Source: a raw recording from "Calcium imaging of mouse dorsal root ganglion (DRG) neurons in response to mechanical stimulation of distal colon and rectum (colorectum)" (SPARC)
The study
The authors image whole mouse dorsal root ganglia (DRG), ex vivo and still connected to the colorectum, to characterize how colorectal afferents respond to mechanical and chemical stimuli and where they lie.

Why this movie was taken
It is one of many recordings collected across ganglia, mice and stimuli, not chosen for what it shows. It films the S1 ganglion of a male, 17.2 weeks, saline group. VGLUT2 sensory neurons express the calcium sensor GCaMP6f (brighter when calcium rises); widefield. The stimulus, read from the file name, is probably graded distension (steps from 15 to 60 mmHg); onset times are not recorded. Only a small share of neurons serve the colon. Top: fluorescence, reduced in size. Bottom: same field, aligned, each spot's rise over baseline relative to its surroundings (black none, white 4%), lightly smoothed; whole-field changes are hidden, and focus shifts, movement or debris can light it up. Rings or crescents there when tissue shifts are probably dust on the optics. 175 frames, one kept in 12 of 2100, about 35 s (timed from this mouse's other recordings); brief events can be missed. Scale not recorded.

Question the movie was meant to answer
Does calcium change in any neurons of this ganglion during the recording, and if so, where and when?

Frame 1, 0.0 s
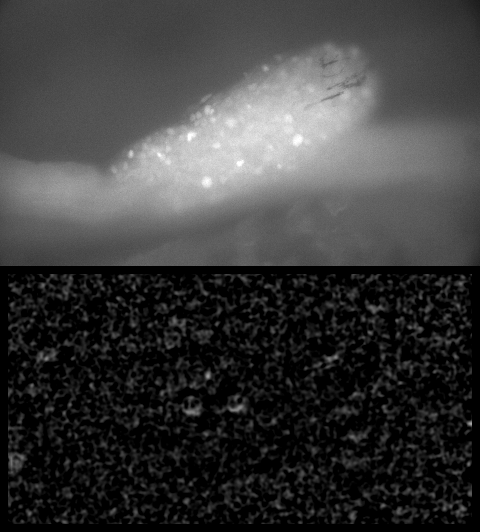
This S1 dorsal root ganglion is a capsule packed with sensory cell bodies, slung along a pale nerve trunk that continues from both ends. Each neuron is pseudounipolar: its single axon splits, one branch running to peripheral targets, here including the colorectum, the other to the spinal cord. In such afferents, stretching the gut wall opens mechanosensitive channels at the endings. Spikes then travel centrally and invade the soma, where voltage-gated calcium channels let calcium in and GCaMP6f brightens within a fraction of a second, then fades more slowly as calcium is cleared. The experiment probably distends the colorectum in steps, asking which few somata respond and at what pressure.

At the start the ganglion looks largely quiet. A few somata already stand out brightly among many dim ones, but a bright resting cell may simply hold more sensor or have higher resting calcium, so brightness alone is not firing. The rise map is mostly noise. One small spot coincides with a soma in the cluster on the ganglion's upper margin, possibly slightly raised calcium, though a slight shift of a bright cell could do the same. The paired rings are probably dust, and the faint streak lies over dark, probably pigmented or vascular, strands at the ganglion's blunt end.

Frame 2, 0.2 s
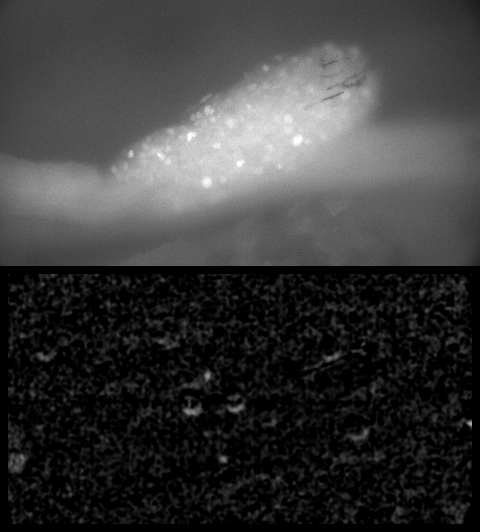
The ganglion shows no established calcium response yet, and the visible somata keep nearly the same brightness. The upper-margin soma flagged earlier still shows its small rise. Persistence makes random noise less likely, but its calcium could simply have been above baseline from the start, or the cell could be slightly displaced.

A second compact spot, barely above noise in the first frame, now emerges near the ganglion's lower edge, below and beside the large bright neuron there but not touching it. No distinct soma is resolved at that point. It could be a dim or deeper neuron beginning to admit calcium after one or a few spikes, since GCaMP6f can rise this quickly, but one faint appearance cannot establish that.

The tissue holds its position between these two frames, so movement does not explain the new spot. The similarly oriented crescents, on the ganglion and well outside it where there are no somata, were there already and only look cleaner as the noise drops; they probably mark a fixed offset from the tissue's usual position. A firing neuron should instead brighten across its whole soma and then decay. Nothing yet indicates that distension has begun.

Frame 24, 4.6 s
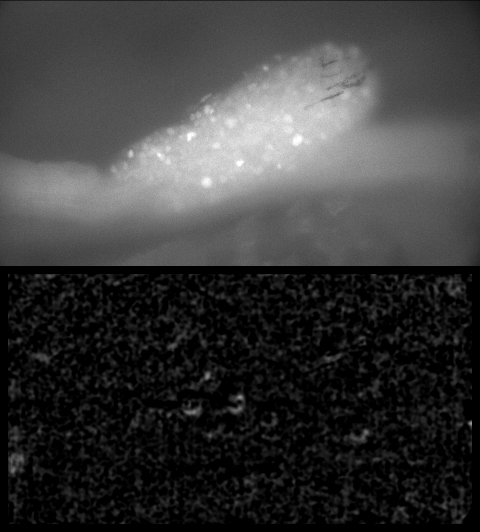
Two adjacent neurons near the ganglion's lower edge probably fire, at partly different times. The one flagged beside the large bright neuron climbs to near the top of the 4% scale by 1.0 to 1.2 s, fades by about 2 s, rises again from 2.6 s to a peak near 3.4 s and is gone by 4.6 s. A second spot, about one soma width closer to the large bright neuron, joins abruptly at 1.0 to 1.2 s, is the brighter of the two near 2.0 s and then fades without joining the second episode. Fast rises and falls within about a second suit brief spiking that admits calcium, which pumps and buffers then clear from GCaMP6f. Each spot stays in its own place while the dust-like crescents barely change, so tissue movement is a poor explanation. Their separate timing favours two neighbouring somata over one cell and its axon. Neither stands out as a distinct soma at rest, so both are probably dim or deep.

In mid-ganglion, the upper tip of one crescent also brightens and dims by 1.6 s, near 3 s and near 4.2 s while the tissue holds still. This could be another neuron under the artefact, but it is not separable from it yet.

The upper-margin soma's steady signal looks more like a fixed offset than firing. With no known distension onset, the transients could be spontaneous, and nothing shows that these cells serve the colon.

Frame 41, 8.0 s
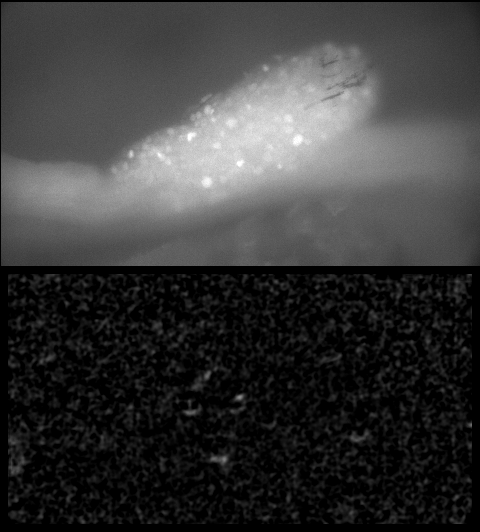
The two neighbouring lower-edge neurons probably fire together here, twice in close succession. The one farther from the large bright neuron gives only weak flickers between 5 and 6.8 s, and the nearer one stays silent. Both then rise by 7.2 to 7.4 s, dip at 7.6 to 7.8 s and are strong again at 8.0 s. A second volley of spikes before pumps and buffers had cleared the first calcium load would give that dip and recovery. Because they rise together, the signal looks like one sideways-stretched spot, but each part keeps the position it had when the cells fired apart. Shared input is possible, and so is chance.

At the crescent tip in mid-ganglion, the compact spot brightens around 6 to 6.8 s and again at 8.0 s, with dips near 5.2 and 7.6 s, while the rest of that crescent changes much less. This strengthens the case for a neuron there, although the overlap keeps it tentative.

The tissue shifts slightly at about 7 s, when the upper-margin signal grows a faint tail along the ganglion's edge. That tail therefore looks more like displacement than recruitment of another neuron. The raised pressure of a distension step could drive the paired firing, but no broader recruitment appears.

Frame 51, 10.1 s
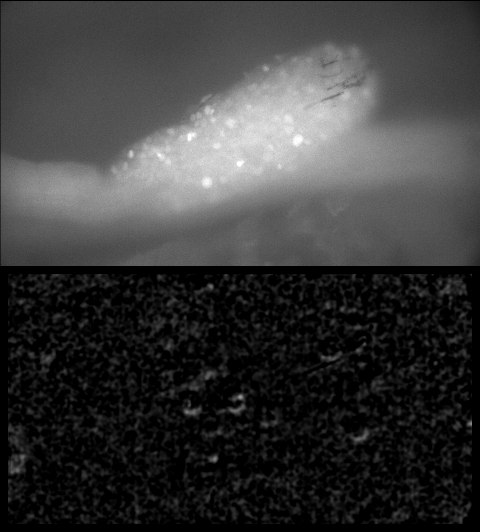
Both lower-edge neurons probably clear the calcium from their last firing, and then only the one nearer the large bright neuron fires again. The farther cell is back to baseline by about 8.7 s and stays there. The nearer cell is down to a faint remainder at 8.9 to 9.1 s, then climbs again from 9.5 s and is compact by 9.7 to 10.1 s. Fast entry with slower removal by pumps and buffers would give this, and its gap since the last peak is only about 1.5 to 2 s. One cell firing while its neighbour rests fits two independent somata better than a single soma with a stretch of axon.

The tissue shifts slightly at about 9.6 s and the crescents sharpen by 10.1 s, so caution is needed, but the spot holds its place and only one of the two adjacent sites brightens. The mid-ganglion spot at the crescent tip peaks near 9.2 s, before that shift, which argues for a real rise there. A faint spot drifting outside the ganglion is probably debris. The upper-margin signal blurs as the tissue shifts, favouring displacement. No other soma clearly responds, so there is no sign of broad recruitment by distension.

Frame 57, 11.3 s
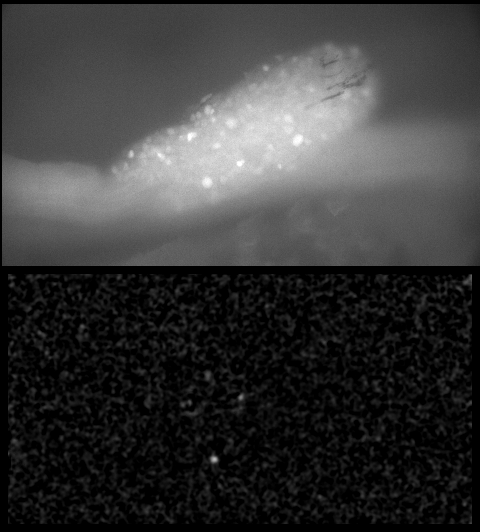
The lower-edge neuron nearer the large bright cell probably completes one calcium transient and starts another, while its neighbour stays silent. Its signal peaks at about 10.3 to 10.5 s, falls by roughly half by 10.9 s, then climbs again and is strongest at 11.3 s. New spikes arriving before pumps and buffers had fully removed the earlier calcium would explain this, and its firing now seems closer together. Rising gut pressure could do that, but so could irregular spontaneous activity.

The tissue jumps to a new position between about 10.9 and 11.3 s, and the crescents nearly vanish as it crosses its average position. The neuron's climb begins by 11.1 s and it brightens as the crescents fade, which makes movement a poor explanation. Its neighbour, only a soma width away, does not change with the jump.

The upper-margin soma's weak signal becomes compact again, so its tail was displacement. In mid-ganglion, the spot at the crescent tip is at its brightest from 10.3 to 11 s and still stands at 11.3 s when its crescent has faded. A second site of activity, probably a dim or deep neuron, is becoming likelier there, though no soma is resolved.

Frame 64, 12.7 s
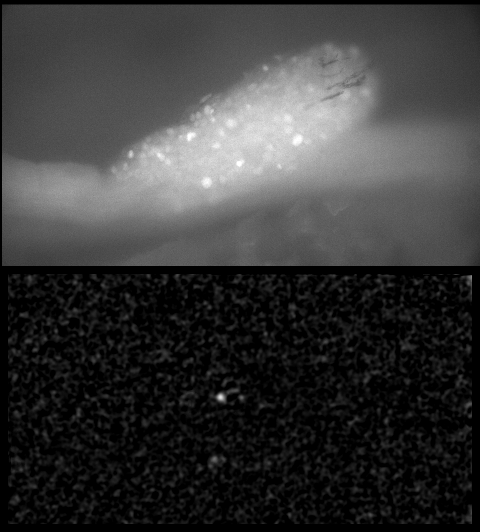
A new neuron probably starts to fire in mid-ganglion as the nearer lower-edge cell recovers. Beside a moderately bright soma, a compact spot flashes at 11.7 s, a rise of about 3 to 4%, sinks back toward the crescent by 12.3 s, then jumps to roughly 6% or more by 12.7 s. The crescent barely changes during that jump and the tissue holds its position, so calcium entry after a few spikes explains it better than a shift. The spot lies at the opposite end of the crescent from the earlier candidate, which rises modestly near 12 s and then fades. That candidate therefore does not simply follow the crescent, but it is still too entangled with it to count as confirmed.

The nearer lower-edge neuron peaks near 11.7 to 11.9 s, then falls by more than half by 12.5 s as pumps and buffers probably clear its calcium. The remainder broadens at 12.7 s because the neighbouring cell, silent since about 8.7 s, begins a weak rise of its own. The cells are still being added one at a time, with no sharp common onset that would point to a shared distension response.

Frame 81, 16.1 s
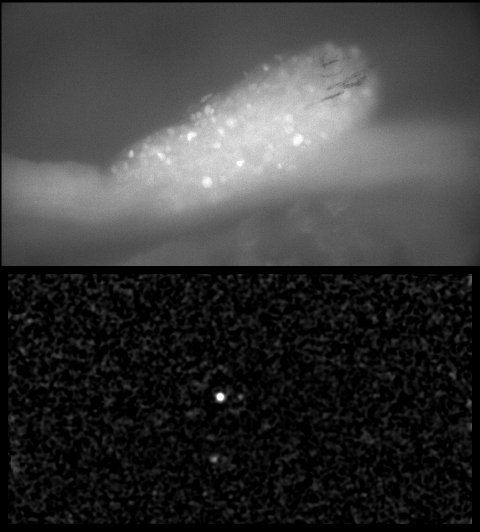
Three neurons now probably fire in overlapping episodes. The mid-ganglion cell, until now seen only in brief flashes, reaches the top of the scale by 13.1 s. In the fluorescence itself it rises about 11 to 12%, well above what the 4% rise map can show, falls to about 4 to 5% by 14.5 s, then climbs back to 11 to 12% by 15.5 to 16.1 s. That deep dip and recovery means a second volley of spikes admitted calcium after much of the first load had been cleared. The spot is round and brightest as the crescents almost vanish, so tissue shift is a poor explanation.

The lower-edge neuron nearer the large bright cell rises again by 13.1 s and, after a dip at 13.5 s, stays high until about 15.5 s, its longest episode so far. Repeated spikes probably kept pace with calcium removal. It then falls to a weak spot by 16.1 s. Its neighbour fires two short transients of its own, near 13.5 and 14.7 s, dropping to baseline between and after them, so the pair is not one cell.

The candidate at the far end of the crescent nearly disappears by 14.3 s and returns weakly near 15.3 s. Shared gut input, perhaps distension, could raise several cells at once, but coincidence remains possible, and no broader recruitment appears.

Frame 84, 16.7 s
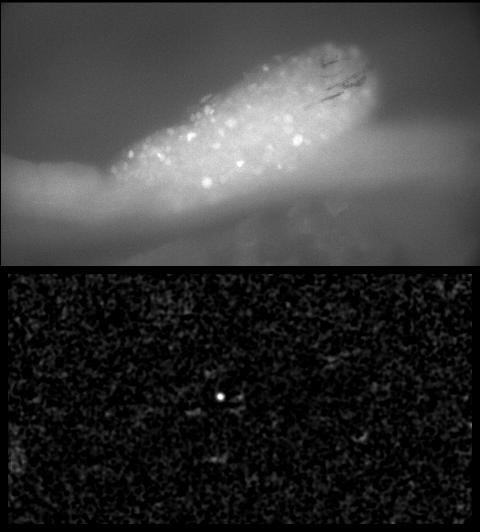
The mid-ganglion neuron has probably stopped or slowed its spiking and is already clearing calcium. Its spot still looks near the 4% ceiling at 16.7 s, but the fluorescence itself falls steadily from about 12% at 16.1 s to about 7% at 16.7 s. That pace, roughly half lost in 0.7 s, resembles its fall between 13.5 and 14.5 s, so no continued firing is needed to explain why it still looks bright.

The lower-edge neuron nearer the large bright cell sinks to a faint spot by 16.5 s and shows a slight upturn at 16.7 s, while its neighbour gives a weak rise beside it. Together they make the sideways-drawn trace. The tissue shifts at about 16.1 s and then holds still: weak crescents return across the ganglion, and a patch appears over the nerve trunk, away from the ganglion's somata.

Across the moderately bright soma from the mid-ganglion cell, the spot at the crescent tip is compact again, strongest near 16.3 s. It appears with the shift, so this rise alone is weak evidence, but it sits where the earlier candidate has repeatedly brightened. Nothing suggests new neurons being recruited.

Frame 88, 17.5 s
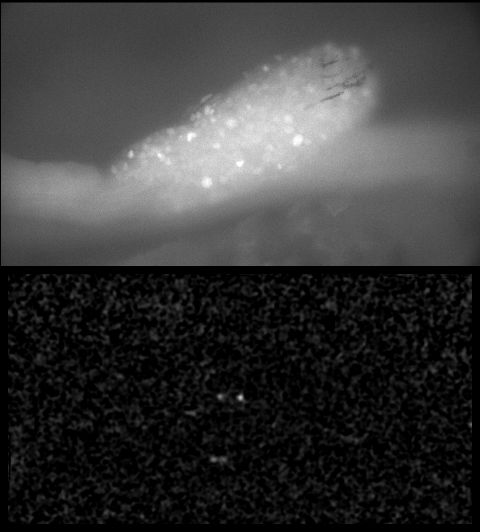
The third mid-ganglion site probably fires as the established cell next to it recovers. Across the moderately bright soma, its faint mark becomes a compact round spot by 17.1 s and is strongest at 17.3 to 17.5 s, while the crescents fade and the tissue holds still. Calcium entry after a few spikes explains that better than a shift. It lies exactly where a candidate brightened and dimmed several times earlier, which makes one dim or deep neuron with repeated transients the likeliest reading.

The established cell drops from about 7% at 16.7 s to under 2% by 17.5 s, a weak spot in the rise map, so pumps and buffers are clearing its last load.

The lower-edge neuron nearer the large bright cell fires again, rising to 4 to 5% at 16.9 to 17.1 s and then fading, with its neighbour weaker beside it until the two parts are nearly equal at 17.5 s. The tissue position does not change over this rise, so a real transient is likely. The staggered timing shows no synchronous recruitment by distension.

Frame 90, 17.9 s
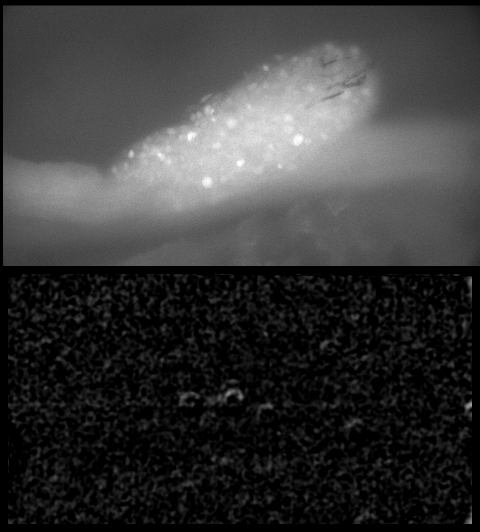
The active neurons mostly lose their calcium signals here, probably because spiking has paused and pumps and buffers are clearing calcium, although a tissue jump at 17.7 s makes the details hard to trust. The third neuron's spot is still compact at 17.7 s, at the end of a newly returned crescent. By 17.9 s it is weaker but still brightens that end of the arc, so its calcium is falling over tenths of a second, as in the earlier transients, and is not lost in a single step. The established mid-ganglion cell sinks into faint texture beside the arc.

The lower-edge pair lies away from the crescents. The cell nearer the large bright neuron keeps fading through 17.9 s. Its neighbour is faint at 17.7 s and shows only a dim trace at 17.9 s, which could be leftover calcium or the start of a new rise. Their differing behaviour argues against a focus change dimming every site together. No additional soma brightens, so nothing suggests wider recruitment by distension.

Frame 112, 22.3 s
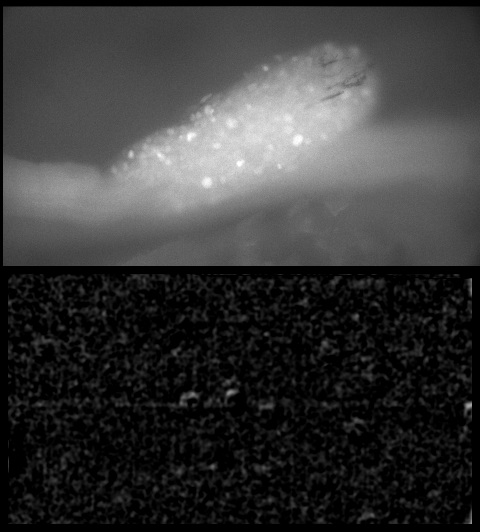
Two neurons probably fire in turn here. The lower-edge neuron farther from the large bright cell starts to rise after 17.9 s, peaks at 18.9 s at about 7%, and stays raised at 4 to 5% until about 20.3 s. It then fades and is lost in noise by 21.1 s. Repeated spikes probably kept calcium entry abreast of removal for over a second; once they stopped, pumps and buffers cleared the calcium within about 0.8 s. Its neighbour beside the large bright cell, the busier one from 9 to 16 s, stays at baseline throughout, which again separates the two cells.

As the farther cell recovers, the mid-ganglion neuron brightens abruptly at 20.9 s, by about 6%, and is mostly gone by 21.5 s, suggesting one or a few spikes and not a long episode. The crescents change little while both cells switch on and off, so tissue shift is a poor explanation. A weak mark below the nearer cell at 22.3 s is close to noise.

The third mid-ganglion site finishes its fall by about 18.7 s and does not return. Alternating activity in so few cells fits intermittent, independent firing; it shows no distension-locked recruitment.

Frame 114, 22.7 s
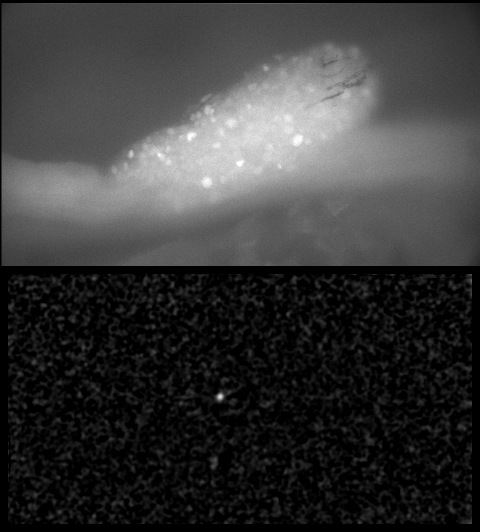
The mid-ganglion neuron probably fires again, about a second after its last signal faded. Only a weak mark lies at its site beside the crescent at 22.5 s, but by 22.7 s a round, compact spot stands out strongly, a rise of about 7%. Spikes invading the soma and opening calcium channels could raise GCaMP6f this fast. The tissue also returns toward its reference position and the crescents vanish in the same step, so movement does not easily explain a spot that is clearest without them. It does make the onset uncertain, because the artefact may have hidden an earlier rise.

The lower-edge neuron nearer the large bright cell also gives a small transient, its first since about 17 s, rising by 3 to 4% at 22.7 s. Its coincidence with the mid-ganglion cell could reflect shared input, though the tissue step at the same moment weakens the inference. The neighbour farther from the large bright cell stays at baseline. No other soma joins, so there is still no sign of broad recruitment by distension.

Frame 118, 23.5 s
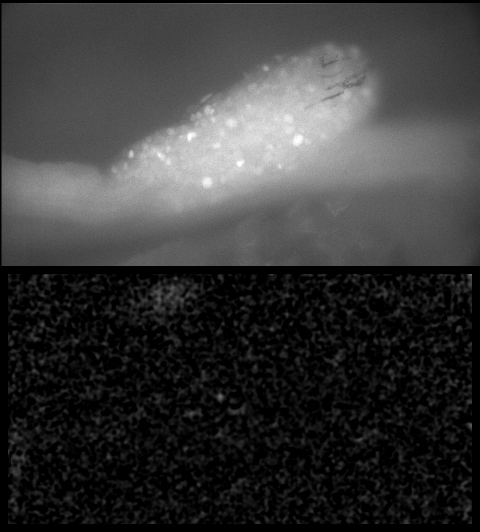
The mid-ganglion neuron completes a single short calcium transient, probably one or a few spikes followed by recovery. Its spot is brightest at 22.9 s in the smoothed map, then falls step by step to a weak remnant by 23.5 s while staying round and fixed in place. Once spiking stops, voltage-gated calcium channels close, and pumps and buffers bring calcium down; the fluorescence loses about half its rise in roughly 0.6 s. With only weak arc texture nearby, this is one of the cleaner decays so far. The cell cleared its much larger load after 16.1 s at a similar pace, so its long episode looks like repeated volleys with ordinary clearance, not one load draining unusually slowly.

The lower-edge neuron nearer the large bright cell lets its small transient fade over the same period and is near noise by 23.5 s. Its neighbour remains quiet.

A diffuse haze grows beyond the ganglion's upper margin, where there are no somata, so it is probably changing background light or out-of-focus material. No other neuron is recruited.

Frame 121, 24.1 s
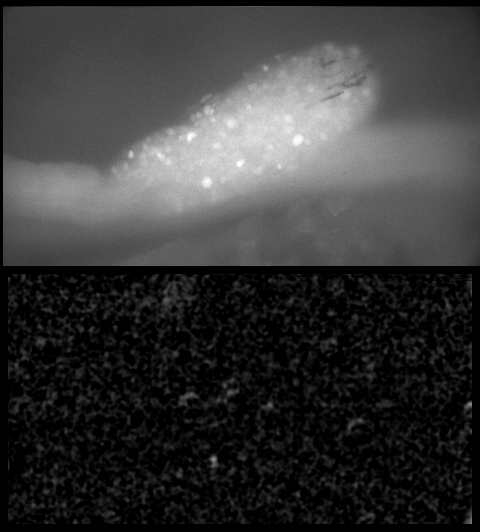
The lower-edge neuron nearer the large bright cell probably fires again as the mid-ganglion cell finishes recovering. Nothing stands out at its site at 23.5 or 23.7 s, a faint mark appears at 23.9 s, and a compact spot is clear by 24.1 s, a rise of about 4 to 5%. Calcium entering the soma with one or a few spikes could produce this. The tissue jumps in the last step, when crescents return across the ganglion, apparently curved the opposite way from the weak arcs at 23.5 s. The faint mark just before that jump and the exact match to this cell's earlier position favour a real transient, but later frames should confirm it. Its neighbour, a soma width farther from the large bright neuron, shows nothing.

The mid-ganglion cell keeps a weak signal through 23.7 s and is nearly lost at 23.9 s, before the crescents strengthen, so the last of its calcium drains a little more slowly than the first part. The irregular patch near its site at 24.1 s, and a faint spot farther along the ganglion, arrive with the shift and are poor evidence for firing. There is no broad recruitment by distension.

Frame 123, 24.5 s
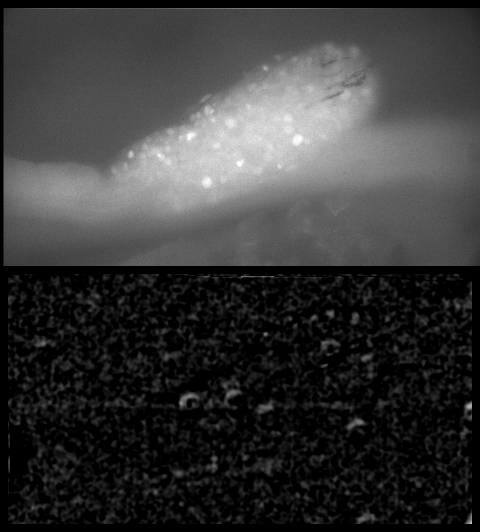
The lower-edge neuron nearer the large bright cell probably completes a short transient, with calcium already falling as pumps and buffers clear it. Its spot, compact at 24.1 s, stays in place at 24.3 s and is fainter by 24.5 s. Tissue displacement keeps growing over these frames, with the crescents sharpening, so a signal made by movement should have strengthened too. Its decline therefore supports real firing, although the shift or a focus change may exaggerate how fast it fades.

The weaker second part beside it at 24.3 s lies toward the ganglion's margin, not at the neighbouring cell's position, so it is probably an edge of the displaced tissue. The neighbour itself stays near baseline until at most a trace at 24.5 s.

The mid-ganglion neuron cannot be read well, because crescents now dominate its surroundings. A pinpoint at a small bright soma on the upper margin toward the blunt end appears with the shift, as do marks around the dark strands, so these are probably displacement rather than recruitment. No convincing new neuron responds to any distension.

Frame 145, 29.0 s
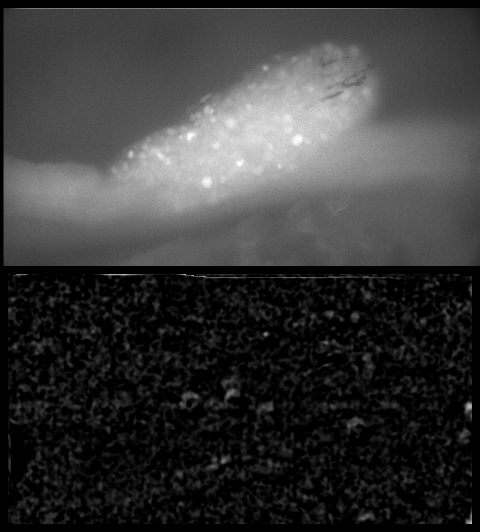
The lower-edge neuron farther from the large bright cell probably fires one short transient, then gives at most weak flickers for about three seconds. Its signal starts to climb at 24.7 s, as its neighbour's last transient fades, peaks at 25.5 s at about 5 to 6% and is lost in noise by 26.1 s. Pumps and buffers can clear a small load that quickly, as in its previous recoveries. The crescents barely change from 24.5 to 28.8 s, so tissue movement does not explain this flash. Coming about a second and a half after the neighbour's peak, and a soma width away from it, it belongs to a different cell.

At 29.0 s both neurons rise together, the farther one more strongly. This is above noise, but the tissue begins to move back around then, so the next frames must show whether it decays like calcium.

The mid-ganglion neuron shows no separable transient. The patch by its crescent stays steady, unlike a transient, although a weak response could be hidden. The pinpoint on the upper-margin soma also persists without a clear rise and decay. Activity is therefore sparser than around 13 to 17 s, with no sign of recruitment by distension.

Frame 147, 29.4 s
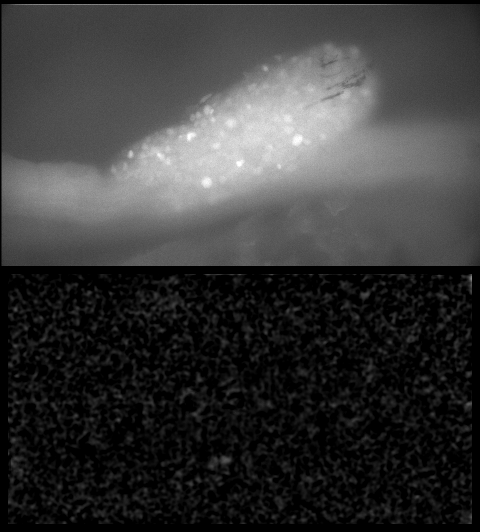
Both lower-edge neurons probably give a small calcium transient together and begin to recover. They brighten to a peak at 29.2 s, the one farther from the large bright neuron more strongly, then both dim by 29.4 s without quite disappearing. One or a few spikes in each, followed by clearance through pumps and buffers, would give this. The tissue is returning toward its reference position and the crescents fade throughout, so a movement artefact should have weakened at 29.2 s rather than grown. The two cells have also risen together near 7.3 and 8.0 s, yet each has fired long episodes without the other. A shared input or coupling between neighbours could pair them at times, but chance overlap of two often-active cells would look the same.

The mid-ganglion patch and the pinpoint on the upper-margin soma sink toward noise along with the crescents, confirming that both were displacement. With that artefact gone, the mid-ganglion neuron looks quiet, and no other soma joins, so there is still no sign of recruitment by distension.

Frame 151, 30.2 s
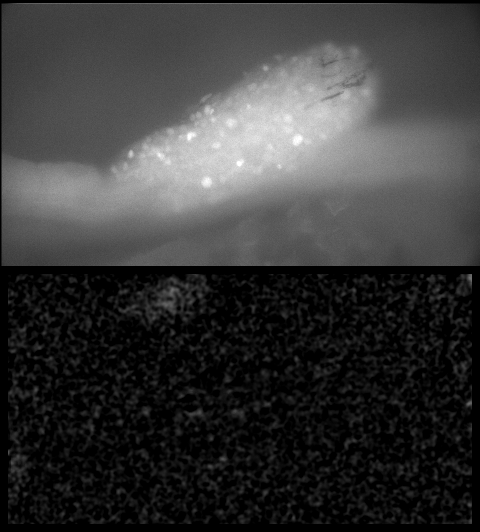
Both lower-edge neurons finish recovering from their joint transient of about 29.2 s. They sink to near noise by 29.6 to 29.8 s, so spiking has probably paused and pumps and buffers have cleared most of the small calcium load within about half a second. The neuron farther from the large bright cell then begins a new weak rise, from near nothing at 29.8 s to a faint compact spot at 30.2 s. The tissue is almost still by then and its neighbour does not join, so one or a few new spikes are the likeliest cause, although the rise is only about 2%.

The mid-ganglion neuron stays without a distinct transient. Two weak marks appear in mid-ganglion by 30.0 to 30.2 s, but they are faint and paired like the displaced dust arcs, so a slight tissue shift explains them better than firing.

The broadest change is a diffuse haze growing beyond the upper margin, outside the somata. As at 23.5 s, it is probably background light or out-of-focus material, and its return now suggests it depends on tissue position or lighting. No new neuron is recruited.

